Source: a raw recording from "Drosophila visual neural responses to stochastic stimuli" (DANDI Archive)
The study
The authors altered ion channel expression in single cell types of the fly motion-detection circuit and imaged neurons in the optic lobe of living flies viewing visual stimuli, to ask how the timing of excitatory and inhibitory inputs sets the speed tuning of motion detection. Tm3 is one of the excitatory inputs to the direction-selective T4 cells.

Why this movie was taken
It is one of many recordings collected to measure visual responses of individual cell types with and without such manipulations. This female fly carries RNAi against the potassium channel slowpoke in Tm3. Tm3 neurons express GCaMP6f (brighter when calcium rises), imaged by two-photon at 930 nm; the file label says "Axons". One grey fluorescence panel, 195 frames, 0 to 59.69 s, each the average of 4 raw frames (about 0.31 s per frame at the stated 13 Hz; a conflicting header says 3 Hz, taken as an error). The excerpt was not chosen for its content, and the stimulus shown during it is not stored. Frames appear already motion-corrected, so jumps or black margins may occur; stripes or uniform flicker are probably stray stimulus light. Contrast is fixed within this movie and set separately for each movie; scale not recorded; orientation may be rotated or mirrored.

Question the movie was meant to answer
How does calcium in Tm3 neurons with slowpoke RNAi vary over time during a visual stimulus session, and where in the field?

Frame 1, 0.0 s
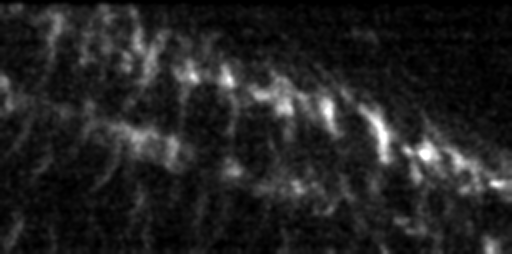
Tm3 neurons carry brightness-increment (ON) signals through the fly's medulla, with roughly column-by-column coverage of visual space. In other work, each receives input largely from the lamina neuron L1 in the outer medulla and sends its axon inward to layers M9-M10, where it excites T4 dendrites, and on to the lobula. T4 compares such inputs over time, so Tm3's response timing helps set its speed tuning. Slowpoke is a BK-type potassium channel opened by depolarization and calcium; losing it may weaken repolarization and so enlarge or prolong Tm3 responses. This recording alone, without a control, cannot show that.

GCaMP6f reveals two oblique strata of Tm3 arbors: a stronger one of swollen, synapse-bearing processes and a dimmer one roughly parallel to it, with thin neurites crossing between them and more fibres beyond. These are probably two medulla layers, or M9-M10 plus a neighbouring level, but orientation does not settle which. The repeated swellings fit the columnar array. A few, including an elongated process and a compact bouton-like spot in the close-up, are much brighter than their neighbours. That could mean higher calcium, more indicator or better alignment with the focal plane; only change over time can separate these.

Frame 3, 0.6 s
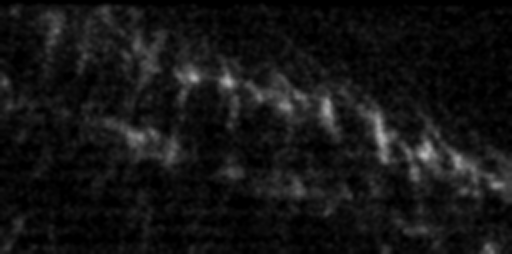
Calcium in the Tm3 neurons is probably falling across the whole imaged array, as if the excerpt caught the end of a shared response. GCaMP6f signal drops in both strata within 0.3 s and is down by almost half at 0.6 s, with the elongated process and its compact neighbour losing much of their brightness and the thin fibres beyond the dimmer stratum nearly vanishing. As ON cells, Tm3 neurons could have been driven together by a stimulus that has just ended, with pumps and buffers then clearing calcium. GCaMP6f's own decay takes a few tenths of a second, so this pace need not reflect slowpoke loss.

The excerpt starts minutes into the session, so neither the laser or screen switching on nor early bleaching is a likely cause. The neuron-free area dims only slightly and the same arbors stay outlined, which argues against stray light and a large focus shift. The same swellings remain the brightest, so part of their lead probably reflects indicator amount or focus rather than momentary calcium.

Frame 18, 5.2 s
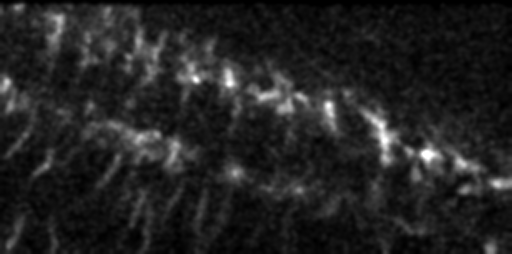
Calcium in the Tm3 array settles to a low level, creeps up unevenly, and then probably steps up sharply as a new shared drive begins. GCaMP6f partly recovers at 1.2 s, is lowest at 1.8-2.5 s, then drifts upward with small reversals. Between 4.9 and 5.2 s it jumps about 1.8-fold within one 0.3 s frame. This recovery argues against bleaching as the cause of the earlier dimming.

The changes are shared but uneven. At 2.2 s the outermost swelling and the nearer of two paired swellings are down the most, while the elongated process keeps more of its signal. Columns viewing different parts of a stimulus could produce this, as ON inputs depolarize Tm3 and calcium enters through voltage-gated channels.

At 5.2 s thin neurites beyond the dimmer stratum stand out, but the arbor pattern matches that just before the jump, so a focus change alone explains it poorly. The neuron-free area also brightens in that frame, to about twice its usual level. Stray or scattered light therefore adds a little, but far less in absolute terms than the swellings gain. The slowness of the earlier drift says nothing about slowpoke loss.

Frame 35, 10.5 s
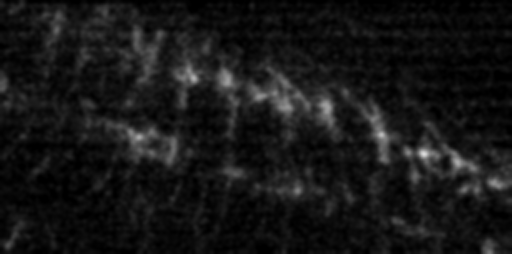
Calcium in the Tm3 array probably stays raised for about 5 s, then drops together, as if a sustained stimulus had driven the cells and ended. GCaMP6f fluctuates but holds a level well above that of the preceding seconds from 5.2 to 10.2 s, with its highest point at 9.5-9.8 s. It then falls by about 40% in both strata by 10.5 s, a pace that calcium clearance and the indicator allow.

Within the plateau, parts of the array differ: the outermost swelling and the bouton brighten strongly by 7.7 s while the arbors at the far end do not, so columns may be receiving unequal drive.

The neuron-free area flickers from frame to frame much more strongly during this plateau than in the preceding low period. Stray stimulus light could do this, and would mark these seconds as a stimulus period. Its change is far too small in absolute terms to account for the plateau. Fine processes, such as the ring of neurites beside the bouton, still come and go, so small focus shifts probably add some of the fast variation.

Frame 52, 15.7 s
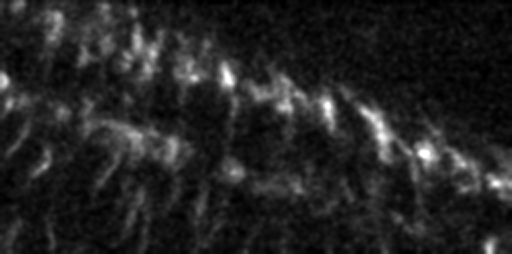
The Tm3 array stays at low calcium for about 5 s, then probably enters a second shared calcium rise. GCaMP6f fades across both strata to 12.0-12.6 s and creeps up to about 14 s, most clearly in the bouton and elongated process. After an isolated brighter frame at 15.1 s and a dark one at 15.4 s, it jumps about 2.6-fold by 15.7 s. ON drive opening calcium channels in synapse-bearing swellings could produce a step this abrupt.

The step is shared: bouton, elongated process and dimmer stratum all gain roughly two- to threefold, so the smaller absolute gain of the dimmer stratum mainly reflects its lower starting brightness. The arbor pattern is similar before and after, which makes focus a weak explanation. The neuron-free area lightens too, but by far less in absolute terms, so stray light is not the main source.

This rise follows the previous one, at 5.2 s, by about 10 s, and the fall at 10.5 s lay midway between them. That spacing suggests a stimulus alternating about 5 s on and 5 s off.

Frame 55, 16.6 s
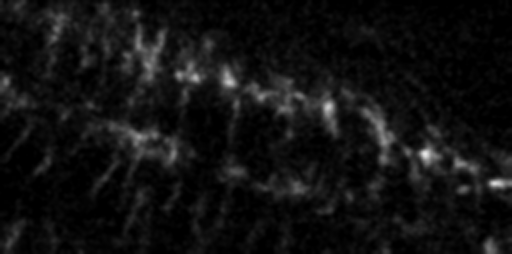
The Tm3 array dims less than a second after its calcium step, but calcium loss probably explains only part of it. GCaMP6f falls modestly through 16.3 s, then by about 40% by 16.6 s. If ON drive had faltered, pumps and buffers could clear calcium this quickly. However, the neuron-free area drops at the same time to well below its usual level, so a loss of background light, or of detected signal across the whole field, contributes.

The fall is shared by both strata and by the thin neurites. The elongated process has lost about half of its 15.7 s signal, while the bouton and outermost swelling have lost somewhat less, so the array is not dimming in perfect unison.

Many arbors stay well outlined as they dim; a forked process in the stronger stratum and several crossing neurites are distinct at 16.6 s, so blur explains this fall poorly. One frame this dark cannot show that the stimulus response has ended, and with no stimulus record or control the decay says nothing about slowpoke.

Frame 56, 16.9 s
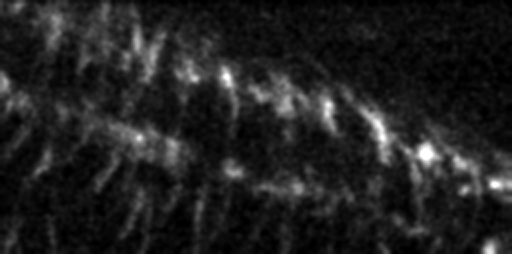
The Tm3 array rebounds within one 0.3 s frame to nearly its 15.7 s level, so the 16.6 s dip was a brief interruption rather than the end of the raised calcium. GCaMP6f doubles in the bouton, elongated process and most of the dimmer stratum alike. The farther of the two paired swellings gains less, having faded less beforehand.

The neuron-free area jumps in the same frame, reversing its earlier darkening. A change affecting the whole field, such as stimulus light or signal detection, therefore contributed to both the dip and the rebound. The neurons change by far more in absolute terms than this background, so added stray light alone cannot make the difference; a flickering stimulus briefly losing and regaining its ON drive to Tm3 could also contribute.

The arbors have almost the same outlines in the two frames, so a shift of the tissue plane explains little. The pace is faster than GCaMP6f decay and clearance should be trusted to report, and it cannot be used to judge slowpoke.

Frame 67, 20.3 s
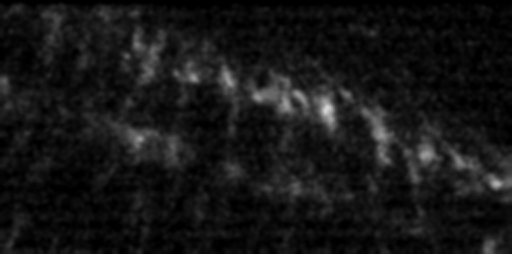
Calcium in the Tm3 array probably stays raised until 19.7 s and then falls as the shared drive ends, completing a second raised period of about 4.5 s. GCaMP6f stays high from 16.9 to 19.7 s apart from brief dips near 17.8 and 18.5-18.8 s, so sustained or repeated ON drive could be keeping calcium up in the swellings.

It then drops by roughly 35% in 0.6 s, a pace the indicator can follow. The drop comes about 10 s after the previous one, at about 10.5 s, which fits a stimulus switching off on a regular schedule better than a chance brain movement. The neuron-free area, which flickered strongly during the plateau, dims only modestly.

The loss is uneven: the bouton and elongated process fade strongly and the neurites beyond the dimmer stratum nearly vanish, while the midway swelling and its cluster still hold much of their signal at 20.3 s. Columns losing ON drive slightly later could explain that; a slight tilt of the focal plane could contribute, because the bouton also turns diffuse. Without a control, the decay gives no measure of slowpoke's effect.

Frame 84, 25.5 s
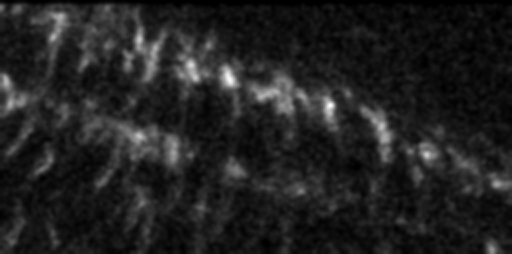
Calcium in the Tm3 array stays low for about 5 s, then steps up for the third time, as if shared ON drive lapsed and returned. GCaMP6f stays at a low level from 20.6 to 24.9 s, with its deepest points at 23.7 and 24.9 s, and then rises more than twofold by 25.5 s. The indicator could follow a rise this fast if voltage-gated calcium channels opened in the swellings. This onset follows that at 15.7 s by about 10 s, so the alternation is holding its pace.

While the arbors are low the neuron-free area is steady, and it lightens only slightly in absolute terms as they surge, so background light cannot supply the rise.

The surge is uneven. The two neighbouring swellings, the arbors on their far side, the dimmer stratum beyond them and the deeper fibres gain most. The bouton, outermost swelling and midway swelling only regain roughly their 20.3 s level. Columns seeing different stimulus regions could produce this, as could a tilting focal plane.

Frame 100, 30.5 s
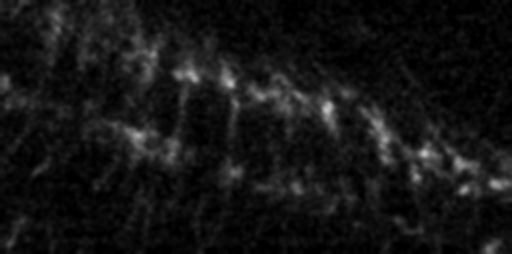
Calcium in the Tm3 array probably stays raised for almost 5 s, with the bouton end joining about 2 s after the far end, and then falls together. GCaMP6f remains high from 25.5 to 30.2 s except for a brief dip at 27.1 s, when the neuron-free area darkens too. Until then the bouton and elongated process stay well behind the far arbors and paired swellings. At 27.4 s the bouton and outermost swelling rise sharply, and by 28.9 s the far arbors have faded while the bouton end remains high. Columns viewing different stimulus regions could receive ON drive at different times in this way.

The arbor pattern around the bouton is similar before and after it brightens, so a tilting focal plane is a weaker explanation than unequal drive, though it could contribute.

At 30.5 s the signal drops by about 40% in one frame, about 10 s after the fall near 20 s. Two crossing neurites stay traceable and a small swelling beside the outermost one keeps most of its signal, so blur alone does not explain the fall. Calcium clearance as drive ends probably does much of it.

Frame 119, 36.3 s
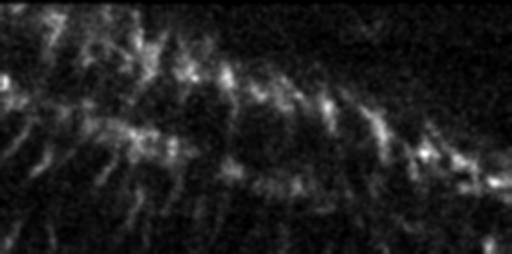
Calcium in the Tm3 array stays low for about 5.5 s and then steps up again, the fourth such onset. GCaMP6f sinks gradually across both strata to its deepest level at 33.2-33.5 s, partly recovers by 34.2 s, hovers at an intermediate level, and after another low frame at 35.7 s doubles by 36.3 s. The gradual sinking is slower than GCaMP6f decay, so it could reflect residual calcium or weak remaining drive tapering off, or a small movement.

The partial recovery is uneven. At 35.1-35.4 s the two neighbouring swellings and far-end arbors are ahead, while the bouton end stays low; by 36.3 s the bouton and outermost swelling have surged as well. Columns driven to different degrees could do this.

The onset follows the previous one by a little over 10 s, in keeping with the alternation so far. The arbors are smeared at the deepest point and sharper at 36.3 s, so focus probably exaggerates the contrast between them. A shift of focus alone would not be expected to keep returning at this interval.

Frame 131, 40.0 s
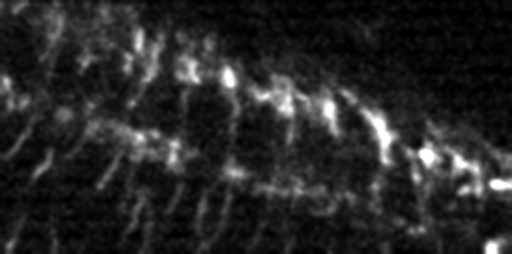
Calcium in the Tm3 array probably stays raised through this whole interval, building most strongly at the bouton end. GCaMP6f fluctuates around a high level from 36.3 to 40.0 s. The bouton reaches its highest level of the interval at 38.8 s, and the elongated process and outermost swelling reach theirs at 40.0 s. Renewed or continuing ON drive could keep calcium channels open in these swellings.

The dip at 39.4 s probably is not a pause in calcium alone, because the neuron-free area also darkens then, to about a third of its usual level. At 40.0 s that area is still darker than usual, so stray light does not explain the rebound.

The arbors at 38.2 and 40.0 s have almost the same outlines, including crossing neurites and the hooked process below the bouton. Yet the bouton is about a quarter brighter and the elongated process about half brighter at the later time. With focus so closely matched, a local calcium rise probably contributes. A small sideways displacement of the brain near 38.8 s passes quickly. The brief dip gives no measure of slowpoke's effect.

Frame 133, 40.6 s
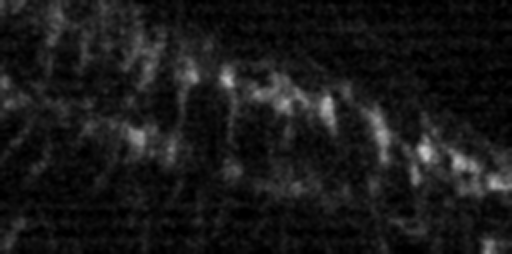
Calcium in the Tm3 array is probably falling as a fourth raised period ends. GCaMP6f drops by about 40% in 0.6 s, in two similar steps, across both strata. If ON drive stopped, pumps and buffers could clear calcium at this pace within the indicator's reach. The fall comes about 10 s after that at 30.5 s, matching the alternation seen so far.

The neuron-free area does not darken, and if anything lightens slightly, so stray light cannot explain the loss. The elongated process falls to about half of its 40.0 s level, while the bouton and outermost swelling keep somewhat more.

Some change of plane accompanies the fall: fibres beyond the dimmer stratum nearly vanish and the bouton's hooked process fades, while one crossing neurite stays distinct. The main swellings keep their places and shapes, however, so movement is probably the smaller contributor. Without a control fly, the decay cannot be used to judge slowpoke loss.

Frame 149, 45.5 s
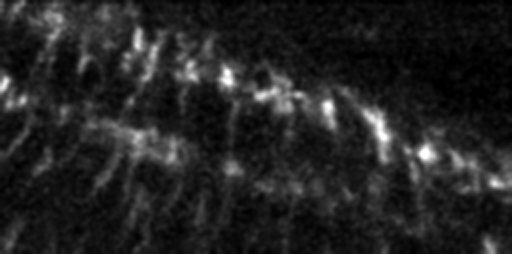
Calcium in the Tm3 array stays low for about 4 s, with one partial and local rise, and then steps up at both ends together. GCaMP6f fades to a low at 41.8 s. Around 42.2-42.8 s the bouton, elongated process and midway swelling regain an intermediate level, while the nearer paired swelling stays lower. The neuron-free area is steady then, so this local rise is not background light; weak or spontaneous drive to some columns, or a change of plane, could cause it.

The array reaches a shared low at 44.3 s. At 44.6 s the bouton and outermost swelling jump, and so do the far arbors and the fibres beyond the dimmer stratum. By 45.5 s the elongated process, the paired swellings and both strata are high. ON drive reaching most columns at nearly the same time could open calcium channels in this way.

The onset comes 9-10 s after the last, keeping to the alternation. Arbors are more sharply outlined as they brighten, so focus may add to the step, but the neuron-free area lightens only slightly in absolute terms.

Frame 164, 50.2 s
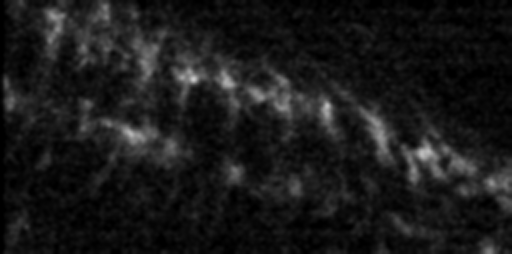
Calcium in the Tm3 array probably stays raised for almost 5 s and then falls as the shared drive ends. GCaMP6f is high from 45.5 to 49.8 s, with peaks at 46.8, 48.3, 48.9 and 49.5 s and brief dips at 46.2, 47.1, 47.7 and 49.2 s. The neuron-free area flickers in step, darkening at each dip, so these fast swings partly follow stimulus or background light and cannot each be read as a calcium event. A flickering stimulus driving Tm3 could also make real changes at this pace.

Between 46.2 and 48.0 s the arbors are well matched in outline, yet nearly every swelling is brighter at the later time, so focus is not the reason.

By 50.2 s the signal has fallen by about a third from 49.8 s in both strata, while the neuron-free area has not darkened below its usual level. That favours calcium clearance, and the timing, about 10 s after the fall near 40 s, fits the alternation. The brain also shifts slightly: the bouton breaks into branching processes and the far fibres nearly vanish. The exact size of this fall is therefore no measure of slowpoke's effect.

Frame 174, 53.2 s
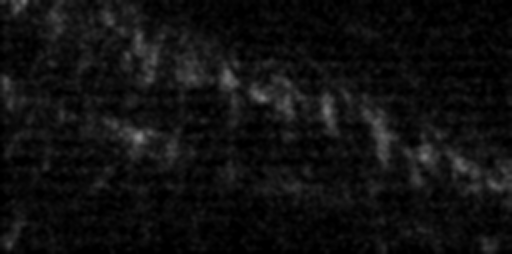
Calcium in the Tm3 array completes its fall within about 0.6 s and then stays low, as expected if the cells are between two periods of shared drive. GCaMP6f reaches a low level across both strata by 50.8 s and varies only modestly until 53.2 s. At 50.8 s the crossing neurite below one of the two neighbouring swellings is traceable to the dimmer stratum, so blur alone does not explain the loss, and calcium clearance after ON drive ended probably contributed.

By 51.7-52.0 s the elongated process, the far-end arbors and the other neighbouring swelling regain a little signal, while the bouton gains little. Weak residual or spontaneous drive could do this, but the fibres beyond the dimmer stratum also sharpen, so the plane may have moved slightly.

The neuron-free area is steady throughout, unlike its strong flicker while the array was bright. That steadiness fits the absence of a flickering stimulus. The lowest point, at 53.2 s, is blurred as well as dim, so its exact depth offers no measure of slowpoke's effect.

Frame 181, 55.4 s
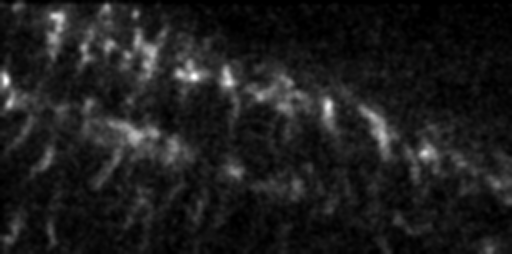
Calcium in the Tm3 array probably rises first in a local, transient event at the bouton end, and about 1.9 s later in a broader surge led by the far end. At 53.5 s GCaMP6f roughly doubles in the bouton, elongated process and midway swelling, while the far arbors, paired swellings and dimmer stratum stay near their low level. This end then fades through 55.1 s. The neuron-free area is steady, so background light is not the cause; spontaneous activity or drive confined to some columns could be, but the arbors around the bouton also change outline between 53.2 and 53.5 s, so a plane shift remains possible.

At 55.4 s the far arbors, farther paired swelling and dimmer stratum brighten sharply while the bouton stays below its earlier peak. This comes about 10 s after the onset near 45 s and is probably the next shared rise of the alternation, again reaching the far end first, as at 25.5 s.

The far-end branched arbor is already well outlined at 54.8-55.1 s, before the jump, so focus alone fits poorly.

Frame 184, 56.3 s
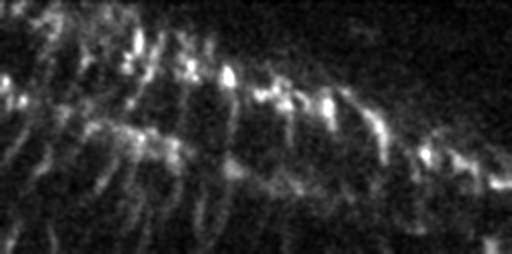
Calcium in the Tm3 array is probably still building after the 55.4 s onset, spreading from the far end toward the bouton. GCaMP6f climbs steeply over about 0.6 s to the highest level of the whole record so far. The far arbors, paired swellings, midway swelling and its cluster lead at 56.0 s; the elongated process and bouton make their main gain by 56.3 s. ON drive reaching columns in turn, and opening calcium channels there, could act this fast.

The last step is partly shared by the neuron-free area, which brightens to well above its usual level, so stray or scattered light inflates that frame. Its absolute gain is small beside that of the swellings, however.

The far-end arbor looks smeared at 56.0 s and crisp at 56.3 s, with a process bearing two small swellings and a beaded neurite now distinct, so a small focus change probably adds detail there. Across the array the arbor pattern otherwise matches well between these frames, which favours calcium entry as the larger cause. The size of the rise gives no measure of slowpoke's effect.

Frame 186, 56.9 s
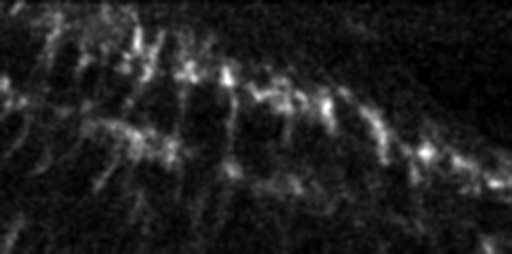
Calcium in the Tm3 array probably remains raised here, settling from the 56.3 s peak rather than ending its response. GCaMP6f drops by about a third over 0.6 s, most in the dimmer stratum and the far fibres, yet at 56.9 s it is still near its level just before the peak and well above that of the preceding low period. Part of the drop undoes the one-frame excess at 56.3 s; some relaxation of drive, with pumps and buffers clearing calcium, could supply the rest.

The compact bouton loses only about a tenth of its signal while the elongated process, midway swelling and far arbors lose about a quarter, so the bouton end, which rose last, is holding its drive longer.

The plane stays nearly constant: the far-end process with two small swellings and the beaded neurite dim in place, and the crossing neurite below the nearer paired swelling is still sharp. The neuron-free area is brighter than usual throughout, so background light does not explain the pattern. The decay gives no measure of slowpoke's effect.

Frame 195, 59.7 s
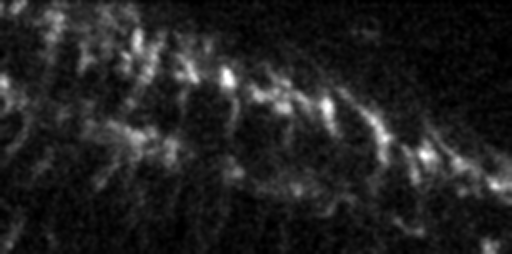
Calcium in the Tm3 array probably stays raised to the end of the record, with only modest variation. GCaMP6f holds a plateau from 56.9 s, edges up in the elongated process and midway swelling at 57.8 s, reaches its highest level of this interval at 58.8 s across most swellings, and eases slightly by 59.7 s. The raised period that began at 55.4 s has then lasted about 4.3 s, so the record stops before its fall would be due.

The arbors are closely matched in outline at 57.2 and 58.8 s, yet about a fifth brighter at the later time, so focus is not the main reason for that rise; continued ON drive could be, though slight background changes may add.

By 59.7 s the far fibres fade, the bouton becomes diffuse and the crossing neurite below the nearer paired swelling loses its lower part, so a small shift of plane probably accounts for part of the easing.

The raised level is no lower than it was a minute earlier, so bleaching has not eroded the signal. Without stimulus timing or a matched control group, slowpoke's effect remains unmeasured.

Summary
Tm3 neurons carry ON signals column by column through the medulla to T4 cells, and the timing of their output helps set T4's speed tuning. Depolarization opens calcium channels in their synaptic swellings; pumps and buffers then clear the calcium, and slowpoke normally helps repolarize the membrane.

Here GCaMP6f signal alternated between raised and low periods of about 5 s each, a 10 s cycle that held for the whole minute. The record opens at the end of one raised period. The array then stepped up near 5.2, 15.7, 25.5, 36.3, 45 and 55.4 s, and fell near 10.5, 20, 30.5, 40.5 and 50.2 s; the last raised period outlasts the record. Swellings in both strata were about 1.5 to 2 times as bright in raised periods as in low ones. Raised levels did not decline over the minute, so bleaching was negligible. Faster swings within raised periods were shared across the field and partly followed background light. Small brain movements changed which fine processes were sharp, but the average arbor pattern was almost the same in raised and low periods, so focus does not explain the cycle.

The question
Largely answered. When: calcium probably rises and falls with a stimulus of about 5 s on and 5 s off. The stimulus is not stored, but the regular cycle, the same 10 s cycle in a control fly and in two of three other slowpoke-RNAi flies, and stronger flicker of the neuron-free background during raised periods all point to it. The background changes far too little to produce the rise itself, and in the control its mean level does not rise at all. The stated times rest on the 13 Hz imaging rate.

Where: both strata take part, and in proportion to their brightness the dimmer one changes as much as the stronger one. The outermost swelling and nearer paired swelling change most; the thin far fibres change least.

No effect of slowpoke RNAi can be judged. Raised-to-low ratios differ widely between the RNAi flies, with the control's inside their range, and this fly's falls, nearly complete within about 0.6 s, are no slower than the control's. One fly and one plane of each is not a test.

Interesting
First, the response did not always start everywhere at once. The far end led the bouton end by one to two seconds at 25.5 and 55.4 s, but the two rose together in the other four cycles. A stimulus whose pattern differs between presentations could drive columns in different orders; a tilting plane could mimic it. Confidence is moderate for the pattern, low for the cause. Logged stimulus frames and a calcium-insensitive red marker would test it.

Second, the bouton end tended to build up over about 3 s within a raised period. In Mi1, the other main ON input to T4, 5 s light flashes give an early transient that relaxes to a plateau [PMC13211874]. The slower build-up here hints at a flickering or moving stimulus rather than a steady flash, or at a difference between cell types or genotypes. Recording Tm3 with steady flashes in control and RNAi flies would separate these.

Third, the bouton, elongated process and midway swelling brightened briefly near 42.5 and 53.5 s, in the low periods, while the background was steady. Spontaneous activity in a few columns is possible, but a plane shift at 53.5 s makes confidence low. Recording in darkness with an inert fluorophore alongside would test it.

